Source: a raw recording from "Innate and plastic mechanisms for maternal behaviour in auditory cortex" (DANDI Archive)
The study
The authors image calcium in excitatory or inhibitory auditory cortex neurons of female mice while playing pure tones, recorded pup distress calls and calls morphed faster or slower. They ask how much of the cortex's sensitivity to pup calls is innate, and how experience with pups and oxytocin shape it.

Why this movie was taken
It is one of many recordings, made in virgin females at baseline, at first pup retrieval and 24 h later. This is mouse NV37 (C57BL/6) at baseline, before co-housing with a mother and litter. One grey panel shows in vivo two-photon imaging of a calcium indicator (type not recorded) in excitatory neurons; a cell brightens as calcium rises with firing. Prototypical calls (most common interval between syllables) and non-prototypical calls were played; the session label lists j1a, j8a and j3a, but sound times are not stored. The clip is 230 frames, 58.62 s, at about 3.9 frames/s, from late in a 1,220-frame recording. Frames are a 5-frame (1.3 s) running mean, smoothed, with fixed contrast and no motion correction, so brief events are blurred and tissue or focus shifts remain. Fine flicker is photon noise. Scale not recorded. The clip was not chosen for its content and may be uneventful.

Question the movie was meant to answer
Do excitatory neurons of a pup-naive female change in brightness during call playback, and if so which cells and when?

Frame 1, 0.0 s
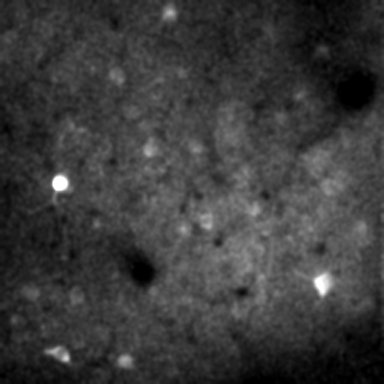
Excitatory neurons of a pup-naive female's auditory cortex sit here in a mesh of their own and their neighbours' dendrites and axons, the neuropil, which gives the diffuse glow between cell bodies. Large dark gaps are probably blood vessels, which hold no indicator; the smallest may be capillaries or unlabelled cells.

Sound reaches these neurons through the auditory thalamus and local cortical connections, while inhibitory interneurons, not reported here, limit how many fire. Each spike opens voltage-gated calcium channels, and calcium binding brightens the indicator; the signal outlasts the spike, typically by hundreds of milliseconds or more. In other work, responses in superficial auditory cortex are sparse, so a call may drive only a few cells. The experiment asks whether pup calls, with typical or altered syllable timing, recruit neurons before any maternal experience.

At this moment most somata are only slightly brighter than the neuropil, consistent with low resting calcium. A few stand out: a saturated round cell with a thin process, an angular soma with tapering corners, and a smaller pair near the lower edge. Their brightness could mean firing, but heavy indicator expression or poor health, especially in the round cell, is equally plausible. One frame cannot separate these; only brightening and decay over time would indicate activity.

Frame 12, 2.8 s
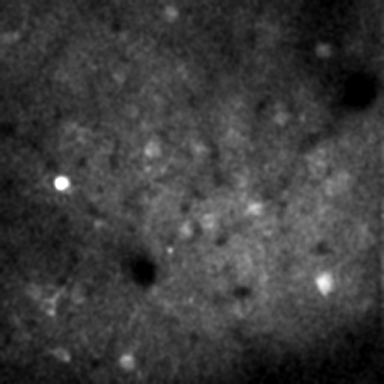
Some excitatory neurons are already clearing calcium while others begin to take it up. The tapered cell near the lower edge dims from about 0.5 s without changing outline, along a smooth curve with a time constant near 2 s, as pumps and exchangers would clear calcium after a burst. The angular soma loses about a fifth of its signal. The round cell's thin process fades by about 1.5 s while its soma stays saturated, perhaps because a thin process clears calcium faster. A pale neuron below the uppermost bright cell peaks near 0.8 s and is fading by 2 s. From about 1.5 s a forked process, probably dendritic, lights up near the tapered cell, followed by a small spot beside the central vessel.

One soma in the central cluster, called the central soma here, and another near the upper vessel brighten modestly, as a few spikes would make them do. The tissue slips sideways by a small fraction of a soma's width between 1 and 2 s. Any depth movement with it could alter small spots more than somata (PMC7318612), but the fine dark gaps keep their pattern, so firing and clearance explain the cells better. No call can be assigned.

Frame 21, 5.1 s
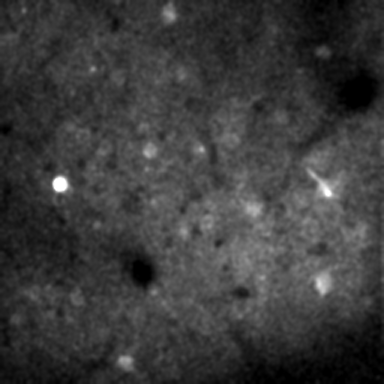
Several excitatory neurons take up calcium in turn, which suggests staggered firing. The central soma brightens to a peak near 3.6–4.1 s, shows a tapering process, probably a proximal dendrite, then loses roughly half of that rise by 5.1 s. The forked process proves to belong to a small ring-like soma, which peaks near 3.6 s and is almost gone by 5 s; the spot beside the central vessel peaks near 3.3 s and fades over a similar time. From 4.4 s a straight process with a swollen end, probably a dendrite joining a soma, brightens quickly beyond the central soma.

Each rise takes about a second, close to the limit set by the frame averaging, and the decays follow at different moments. Calcium entry through voltage-gated channels followed by clearance predicts this pattern. A change of plane would affect neighbours together, yet the indicator-free gaps keep their shape beyond photon noise and most somata do not follow. The angular soma keeps dimming smoothly, so it is probably still clearing calcium from activity before the clip. Whether a call drove any of these neurons cannot be told.

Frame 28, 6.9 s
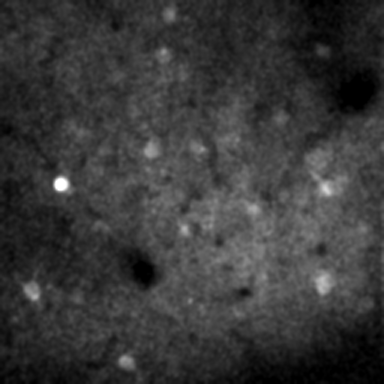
Two more excitatory neurons probably begin to fire. A soma with fine processes, probably dendrites, stands out to the side of the central vessel from about 6.1 s and is still climbing at 6.9 s. Another, below the uppermost bright cell, brightens over the same second. Their near-coincidence could reflect a shared input, but with so many cells firing at separate moments, two rising together is not surprising.

The straight process peaks near 5.5 s, then fades mostly along its thin shaft and keeps a brighter end. A thin dendrite has more membrane for its volume than a soma, so pumps and exchangers should empty it first. A pale, rounded soma becomes apparent beside it as it fades. The small indicator-free gaps nearby stay as they were, within photon noise, so movement in depth is not needed to explain these changes.

The angular soma continues its slow, smooth decline while the cell near the lower edge stays similarly bright. The network shows no general recruitment.

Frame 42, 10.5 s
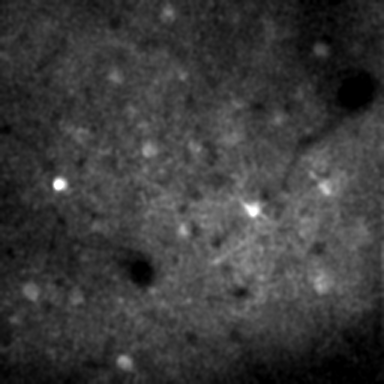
The central soma is very probably firing again, more strongly than near 4 s. It stays dim until 9.2 s, then brightens almost to saturation by 10.0 s and remains bright at 10.5 s, with processes, probably dendrites, extending from opposite corners. A burst of spikes could flood soma and proximal dendrites with calcium together. A thin, straight process just beyond it appears at the same time, but its connection to that soma is not visible.

Other cells complete calcium transients. The neuron to the side of the central vessel peaks near 7.4 s and has dimmed by half about a second later, its fine processes fading by 8.2 s; the soma below the uppermost bright cell peaks near 7.2 s. A spot above the central vessel, perhaps a bouton or dendritic swelling, brightens and fades around 8.7 s. The earlier straight process fades, then recovers part of its brightness by 10.5 s, as fresh spikes in the same neuron would cause. The surrounding gaps keep their pattern, so a change of plane explains none of this well. The angular soma goes on dimming, and most somata show no comparable rise.

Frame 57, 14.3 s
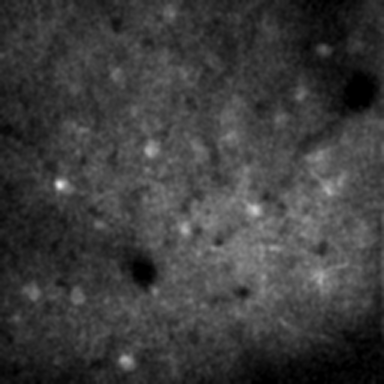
The central soma now shows the decay that a calcium transient predicts. It falls from near saturation at 10.5 s to a moderate glow by about 13.1 s, as pumps and exchangers would clear calcium after a burst, and its corner process fades too. It levels off above its brightness before 9.2 s, so it may still be firing a little.

Other neurons follow their own timing. The small soma below it brightens, peaks near 11.8 s and falls back by about 13.3 s. A neuron near the upper vessel brightens from about 11 s, peaks around 12.3 s and is fading by 13.8 s while its neighbour barely changes, suggesting a few spikes. Horizontal processes light up from 13.1 s.

The round cell leaves saturation and loses about half its signal. Its shrinking bright core reflects falling brightness, and the dim shoulder left exposed is probably a paler neighbour. This is calcium clearance, which means the cell was active rather than simply overfilled with indicator. The angular soma has by now faded to a pale glow, with radiating processes, probably dendrites, brightening across its place. Without sound times, no call response can be assigned.

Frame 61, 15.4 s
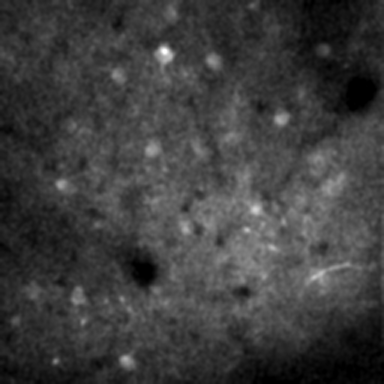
Two excitatory neurons at the upper edge of the network fire almost together. Neither soma stands out at 14.3 s; both appear by 14.6 s, and one climbs nearly to saturation by 15.4 s with a thin process, probably a proximal dendrite or axon, extending from it. Calcium entry during a burst would load soma and process like this. A third soma, nearer the upper vessel, starts later, mostly after 14.8 s. The steady climbs may be quicker events stretched by averaging.

About ten sites, several of them small spots below the central vessel and near the lower edge, begin to brighten within half a second of 14.6 s. A shared input could excite the neurons that own these somata and processes together. The tissue also slips slightly sideways around then, which may add to the smallest spots, but it could not take a soma from invisible to near saturation while others hold still. One curved process, probably a dendrite, sharpens across the place of the faded angular soma. The central soma barely changes, so excitation is not general, and the round cell dims further as its calcium clears.

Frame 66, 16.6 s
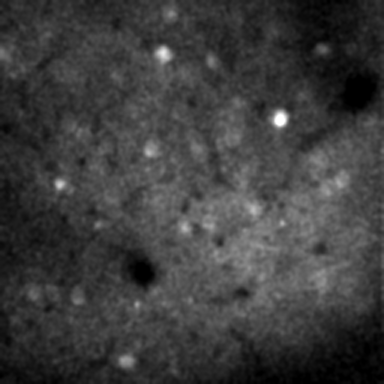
The excitatory neuron nearest the upper vessel is very probably firing a burst. Its soma, already brightening in the last note, climbs fast from 15.4 s, saturates by about 16.1 s and stays clipped at 16.6 s, hiding its true peak. Successive spikes adding calcium faster than pumps and exchangers remove it would produce this climb.

The two upper-edge neurons part company. The brighter one stays near saturation, dipping only modestly after about 15.9 s, while its partner dims from its peak with a time constant near 3 s. They started together, so a different number of spikes, or continued firing in the brighter cell, probably separates them; a plane leaving both would dim both. The curved process and the spots below the central vessel fade within about a second, as expected of thin processes that clear calcium quickly.

The central soma changes little and the vessel's dark branch stays in view within photon noise. Activity is selective, and without sound times no call can be linked to it.

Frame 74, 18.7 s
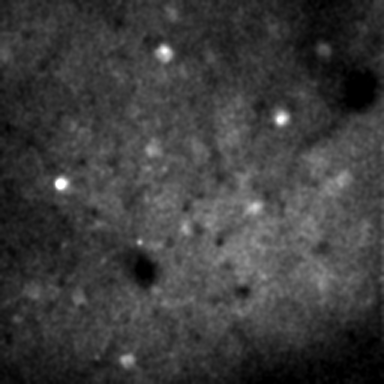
The excitatory neuron nearest the upper vessel is clearing calcium. Its soma leaves saturation from about 17.4 s and by 18.7 s is a smaller bright core with a softer rim, while the vessel's dark branch stays clear. That strengthens the case for a burst, with pumps and exchangers now outpacing entry.

The round cell does the opposite, jumping from a dim core at 16.4 s to a saturated disc by 17.4 s and holding there. So fast a rise in one cell, in place, with its surroundings unchanged, is best explained by renewed spiking. It also shows that the earlier dimming was calcium falling in a living, active neuron. The brighter upper-edge neuron, which never fully cleared, rises again to a second peak near 18.4 s, as another group of spikes would produce.

A spot below the central vessel peaks near 17.2 s and is lost by 18.4 s, while another above the vessel brightens from about 17.5 s, probably calcium in small axonal or dendritic swellings. That second spot brightened in the same place near 8.7 s, which suggests it is firing again. Few other somata brighten, so recruitment remains limited.

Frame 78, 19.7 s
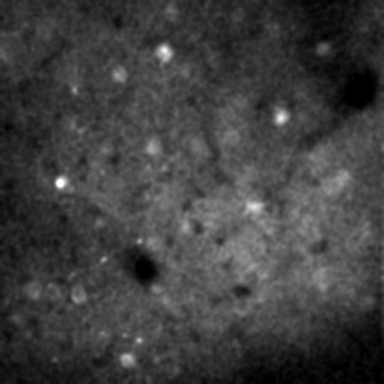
Several excitatory neurons beside the central vessel now show their internal layout, possibly because their midplanes shift slightly into focus. Between 18.9 and 19.7 s, three pale somata there resolve into rings or partial rings around darker centres. That pattern suggests an indicator held in the cytoplasm and largely excluded from the nucleus, as is common for healthy cells; nuclear filling is a known sign of poor health with these indicators (PMC4177405). The neighbouring rings sharpen without growing brighter, which fits a small movement better than firing.

Other structures do brighten. A pale soma near the uppermost bright cell rises steeply from 19.0 s, very probably firing. A bead on a thin process beside the central vessel strengthens to a peak near 19.7 s, and small spots above the cell near the lower edge appear from about 19.3 s. These may be axonal or dendritic swellings taking up calcium, although structures this small are the most sensitive to slight depth movement.

The neuron nearest the upper vessel keeps dimming while the vessel's dark branch stays visible, consistent with clearance after a burst. Activity is growing in places, not across the whole network.

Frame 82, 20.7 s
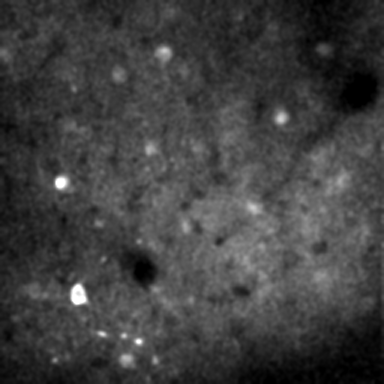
One excitatory neuron beside the central vessel is very probably firing, the most convincing calcium transient so far. Its soma, one of the three rings in the last note, brightens in place from a pale ring to near saturation within a second, keeping its outline and slightly darker centre. Calcium entering during a spike burst would light the cytoplasm this way. The steady climb could be an abrupt rise spread out by the frame averaging. The two adjacent rings show no comparable rise, so activation is selective.

A row of beads below it brightens in place over nearly the same period, starting slightly before the soma, with weaker gains in spots beside the cell near the lower edge. These are probably dendritic or axonal swellings taking up calcium, though no link to the soma is visible.

Elsewhere the pale neuron near the uppermost bright cell peaks at about 20.2 s and is already fading, and that uppermost cell dims as its own calcium clears. The neuropil as a whole is also slightly brighter than before, as wider input would make it. Without sound times, the trigger could be a call or spontaneous activity.

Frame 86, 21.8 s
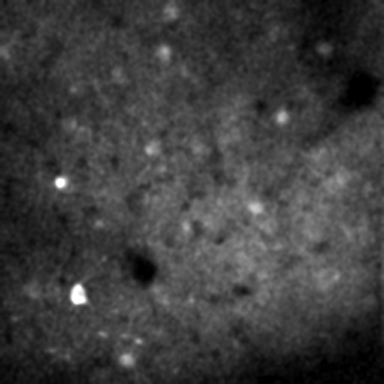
The neuron beside the central vessel stays loaded with calcium, with no sign of clearance yet. Its soma remains clipped, which hides any early fall. The darker centre fills in by about 21.2 s as faint processes, probably proximal dendrites, emerge from its upper and lower ends. Continued spiking could do this, since more calcium would light the dendrites and the cytoplasm above and below the nucleus, and light from a very bright rim would spread across the small dark centre.

The beads below part company with it, falling to half their peak by about 21.8 s. Thin processes can clear calcium faster than a soma because they have more membrane for their volume. Beads of another neuron that fired only briefly would look the same, since no connection is visible. Spots beside the lower-edge cell and the central vessel fade over the same second.

The uppermost bright cell continues to clear, while a pale soma at the upper edge and the tapered cell near the lower edge brighten weakly, perhaps after a few spikes. The upper vessel's dark branch stays the same within photon noise. Most other somata change little, so recruitment is not general.

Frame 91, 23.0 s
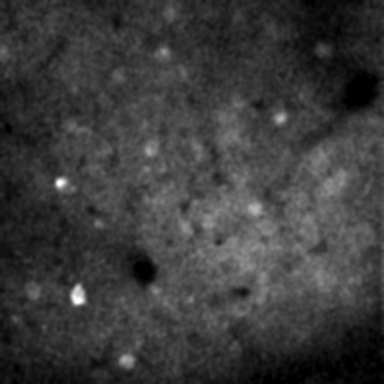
The neuron beside the central vessel has begun to clear calcium. Its soma dips below saturation between about 22 and 23 s, first in its lower part, with its outline unchanged, as pumps and exchangers overtake entry. Its faint processes vanish between 22.0 and 22.5 s, ahead of the soma, as expected of thin dendrites with much membrane for their volume. The last beads below go over the same half-second, so several thin compartments have emptied together.

Other active neurons are clearing as well. The round cell loses about a quarter of its signal after 21.5 s and regains its dim shoulder, which is probably a second, paler cell seen again once the glare beside it falls. The brighter upper-edge neuron and the one nearest the upper vessel also keep dimming at their own rates. The fine dark gaps keep their pattern, so these separate declines do not need a shift of plane.

A pale ring-like soma remains visible beyond the burst candidate without a clear rise. No new recruitment is evident, and the network appears to be settling after the activity near 20 s.

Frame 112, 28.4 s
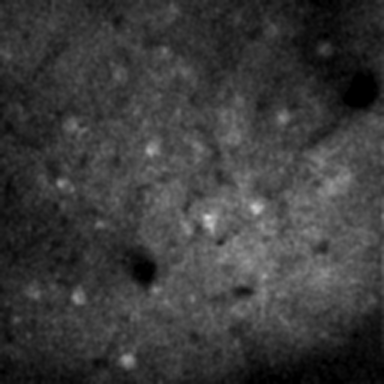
The neuron beside the central vessel now shows the decay its burst lacked. Its soma dims steadily in place from 23.0 to 28.4 s, following a single exponential with a time constant of about 4.4 s, while the paler ring beside it holds nearly steady. Calcium clearance fits this; such slowness suggests tapering spiking or a heavily loaded indicator.

A pale neuron below the uppermost bright cell gives the cleanest complete transient: its round soma is bright by 24.1 s, strongest around 24.6 s, fading by 25.6 s and back near baseline by 26.6 s. A brief burst probably drove it. The neuron with the straight process, beyond the central soma, rises and falls at almost the same time, peaking near 24.3 s, so two cells may have shared an input or simply coincided.

The round cell also loses its bright core, mostly after 25.6 s, while its pale neighbour persists; this is falling calcium. A central-cluster soma brightens unevenly and is strongest at 28.4 s, perhaps starting to fire. Activity looks sparse and staggered, and no call can be assigned.

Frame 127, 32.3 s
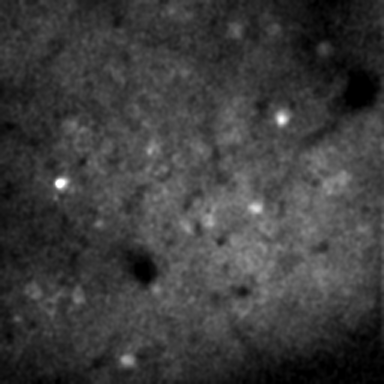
Several excitatory neurons take up calcium within about a second of one another. The round cell stays dim through about 31.0 s, then its core is saturated by 31.7 s, an abrupt calcium rise even after frame averaging. The neuron nearest the upper vessel also brightens between 31.0 and 31.7 s and nears saturation by 32.3 s. A soma at the upper edge and the small ring-like soma with a forked process start at nearly the same time and are still climbing. The central and lower-edge somata hold steady and the gaps keep their pattern, so a change of focus or of general excitability explains little of this.

A shared input, from sound or from local connections, could recruit these separated cells together. The case is suggestive only. The upper-edge soma is a different cell from the two that fired near 15 s, and the round cell then joined about two seconds late, so this is not a clean repeat of one ensemble. With many neurons firing repeatedly, some coincidences are also expected by chance.

The central-cluster soma fades from about 29 s, and the neuron beside the central vessel finishes clearing. No call can be assigned.

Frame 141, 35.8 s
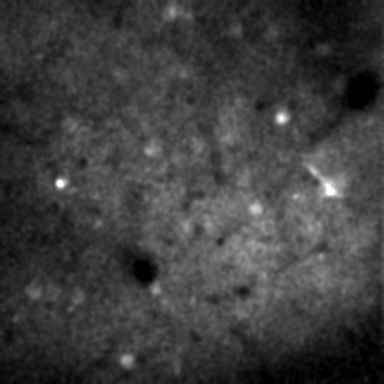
The excitatory neuron with the straight process is very probably firing again. The process, probably a proximal dendrite, and its swollen base are absent at 34.6 s, appear by 35.3 s and reach near saturation at the base by 35.8 s, as spikes loading both with calcium would produce. The same structure lit up near 5.5, 10.5 and 24 s in the same place, so this looks like one neuron firing repeatedly. A small indicator-free gap nearby seems thinner at this moment, but a spot beside it brightens too and would fill part of it, while the surrounding texture is unchanged; movement in depth is therefore not needed.

The neuron nearest the upper vessel peaks around 33.5 s, then dims while the vessel's dark branch persists, consistent with clearance after a burst. The round cell dips to a minimum near 33.8 s and recovers by 35.3 s, probably a second group of spikes on a partly cleared transient. The ring-like soma with the forked process peaks near 33.0 s and is gone by about 34.5 s, and a soma at the edge of the central vessel peaks near 34 s. These cells now run on separate schedules.

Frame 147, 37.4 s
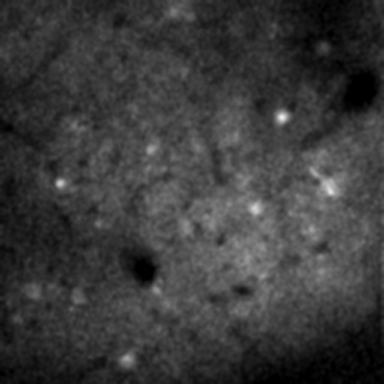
The neuron with the straight process is clearing calcium after its burst. Process and base hold through about 36.3 s, then dim steadily, along an exponential with a time constant near 3 s. By 37.4 s the far end of the process is nearly lost, while the base remains a smaller streak within a paler, rounded glow. Thin dendrites have more membrane for their volume than somata, so pumps and exchangers empty them first, and the same order was seen as this neuron faded after 5.5 s. The rounded glow was there before the process lit up, so it is probably resting indicator in neighbouring somata and not a new depth of tissue.

The small spots nearby fade over the same period, which returns the adjacent indicator-free gap to its usual compact shape. The round cell dims by about a third, consistent with clearance. The neuron nearest the upper vessel continues its slow decline and the central soma and lower-edge cell change little, so the network shows no marked new recruitment.

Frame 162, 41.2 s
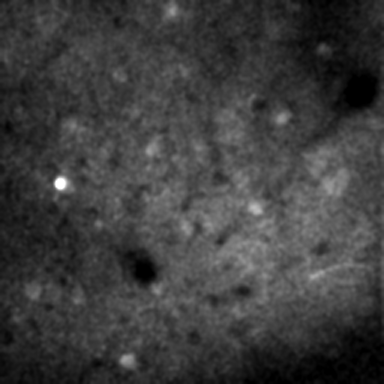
The round cell is probably firing again, with repeated spikes adding calcium faster than it can be cleared. Its core is still modest at 37.9 s, clips by 38.7 s, sags slightly near 40 s, and the saturated disc is widest at 41.2 s, which suggests two groups of spikes. The central soma and lower-edge cell show no comparable rise, so excitation is selective.

The neuron nearest the upper vessel dims gradually in place over the same interval, a passive clearance of its earlier burst. The two cells move in opposite directions here, but one is simply emptying on its own slow time course while the other fires. Independent firing is enough; the movie gives no evidence of inhibition between them.

The straight process has gone by 38.7 s, leaving the two pale, rounded somata that were visible before it lit up. From about 40.7 s a long curved process, probably a dendrite or axon, brightens below them, along the same course it took near 15 s. Its return in the same place suggests calcium entry in one recurring process. A soma at the upper edge also begins to climb by 41.2 s.

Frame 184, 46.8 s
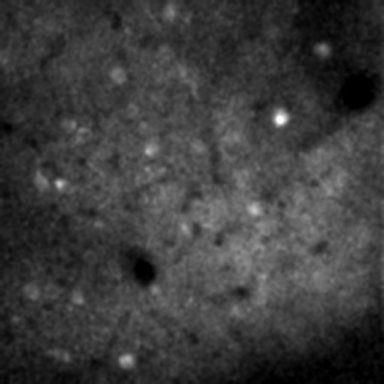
The excitatory neuron nearest the upper vessel has very probably fired a new burst, while the round cell clears calcium. The neuron's soma dims to a low near 44.0 s, recovers modestly by 45.1 s, then jumps to near saturation between 45.8 and 46.8 s. A few spikes followed by a stronger volley would raise calcium in two such steps. The pale soma beside the vessel also brightens from about 44 s to a plateau near 46 s, so both cells may have received early input, but only one shows the later jump.

Other neurons fire in turn. The upper-edge soma peaks near 42.2 s, almost with the curved process, and then fades. The tapered cell near the lower edge, bright when the clip began, lights up again in the same place from about 44 s, peaks near 45.3 s and decays with a time constant near 2 s.

The round cell shrinks steadily from a clipped disc to a small core as its calcium falls, and a pale soma beside it begins to brighten by 46.8 s. The central soma changes little. Without sound times, no call can be linked to any burst.

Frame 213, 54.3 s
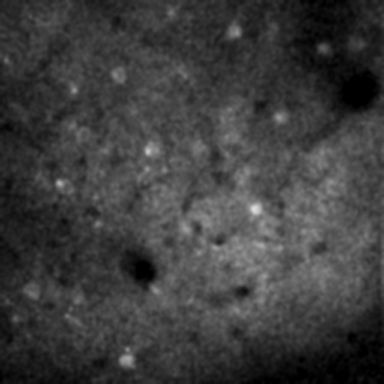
The excitatory neuron nearest the upper vessel completes a calcium transient, which strengthens the case for a burst. Its soma stays clipped through about 48.1 s, then dims in place with a time constant near 3 s to a small, pale core by 53.0 s, while the vessel's dark branch stays visible and the central soma changes little. Pumps and exchangers clearing calcium explain this.

Other neurons follow at different times. The pale soma beside the round cell peaks near 47.4 s and has lost half of its rise a second later, a brief transient. An upper-edge soma is absent at 49.4 s, faint at 50.7 s, brightest near 52.0 s and dimmer by 54.3 s, probably a short burst; it is the cell that also rose near 32 s. The pale neuron below the uppermost bright cell returns by 51.7 s, peaks near 52.5 s and ends as a ring, probably after a few spikes, with its cytoplasm still brighter than its nucleus.

A soma beside the upper vessel brightens around 53.0 s, and scattered beads at 54.3 s may be axonal or dendritic swellings with raised calcium. Activity remains sparse and staggered, with no assignable call.

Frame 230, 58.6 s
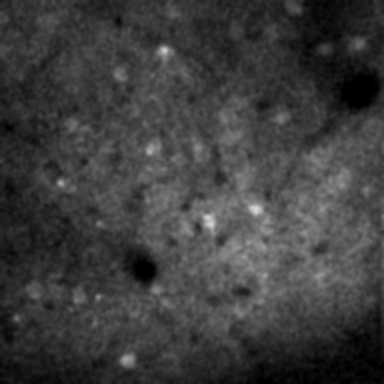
Three excitatory neurons very probably fire in quick succession as the clip ends. The pale ring-like neuron below the uppermost bright cell fills in and brightens from 55.8 s, peaks near 57.1 s and is dim again by 58.6 s. This resembles its transient near 25 s, and its fixed outline favours a brief spike burst over a focus change. As it peaks, a soma above it and another near the centre emerge, both nearly saturated by 57.9 s with a short process, probably a proximal dendrite, then dim slightly.

Neither stood out at 56.3 s, but both had been active before, the upper one most strongly near 15–18 s and the central-cluster one near 28.5 s. Known cells brightening again in their old places while the gap beside the central one persists is what renewed firing predicts. A shared input could link the two, though one coincidence proves little. The upper-edge soma goes on fading after its peak near 52 s, and a soma beside the upper vessel is rising in the last frames.

Overall, this pup-naive cortex shows sparse, staggered calcium transients, several of them repeated in the same cell, but without sound times none can be called a pup-call response.

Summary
Excitatory neurons of auditory cortex receive sound-driven input through thalamus and local circuits, and inhibition keeps firing sparse. Spikes admit calcium, which brightens the indicator until pumps and exchangers remove it.

Here a set of neurons brightened at different times, each rising within about a second or two and then fading more slowly in place. The neuron beside the central vessel loaded with calcium by 20.7 s and cleared by about 29 s. The neuron nearest the upper vessel brightened at 15–17, 31–34 and 45–47 s, fading after each. The round cell, saturated at first, fell and rose repeatedly and was dim by 58.6 s. A pale neuron below the uppermost bright cell fired briefly near 20, 25, 52 and 57 s. The tapered cell, the straight process and the curved process each lit up more than once along the same course. The angular soma faded smoothly over the first 15 s, so it cannot serve as a steady reference.

The tissue slipped sideways by a small fraction of a soma's width, but the pattern of fine dark gaps stayed the same to the end. A slight depth movement may touch the smallest beads; it cannot explain the somatic transients.

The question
This movie answers the question partly. Individual excitatory neurons very probably changed calcium: the frame at 20.7 s against 14.3 s shows the neuron beside the central vessel rising while its neighbour stays pale, and the notes follow its decay to 28.4 s. The neuron nearest the upper vessel is bright at 16.6, 33.3 and 46.8 s but pale at 14.3 and 58.6 s. The pale neuron's events near 25 and 57 s, and the straight process at 5.1 and 35.8 s, are equally clear.

Whether calls caused any of this is not answered at all. Without sound times, evoked and spontaneous firing look alike, and prototypical and altered calls cannot be compared.

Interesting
1. A row of beads below the neuron beside the central vessel brightened with it near 20.7 s, then faded first. They could be swellings on its dendrite or axon clearing calcium quickly, or part of another cell that fired briefly. Confidence is low. Volumetric imaging or single-cell labelling would trace the connection.

2. Calcium stayed high for seconds. Fitted decay times ranged from about 2 s in the tapered cell to 4–5 s in the neuron beside the central vessel and about 9 s in the angular soma. In other work the half-decay of one slow indicator was 1.8 s when expressed by virus and 0.65 s in a transgenic line, a difference that may come from weaker buffering at lower indicator concentration (PMC4177405). Prolonged firing or strong buffering could therefore explain the slow cells. I am confident of the slow decay, but not its cause. Cell-attached recording across expression levels would separate these.

3. Several neurons sometimes rose within a second, near 14.5, 31 and 57 s, as a shared input would make them do. Among twenty somata followed through the clip, however, no more than five rose together, which is no more than independently shifted timing would give. The round cell and the neuron nearest the upper vessel likewise showed no consistent opposition. One minute is a weak test. Aligning many trials to the sound times would settle whether these coincidences are call responses.

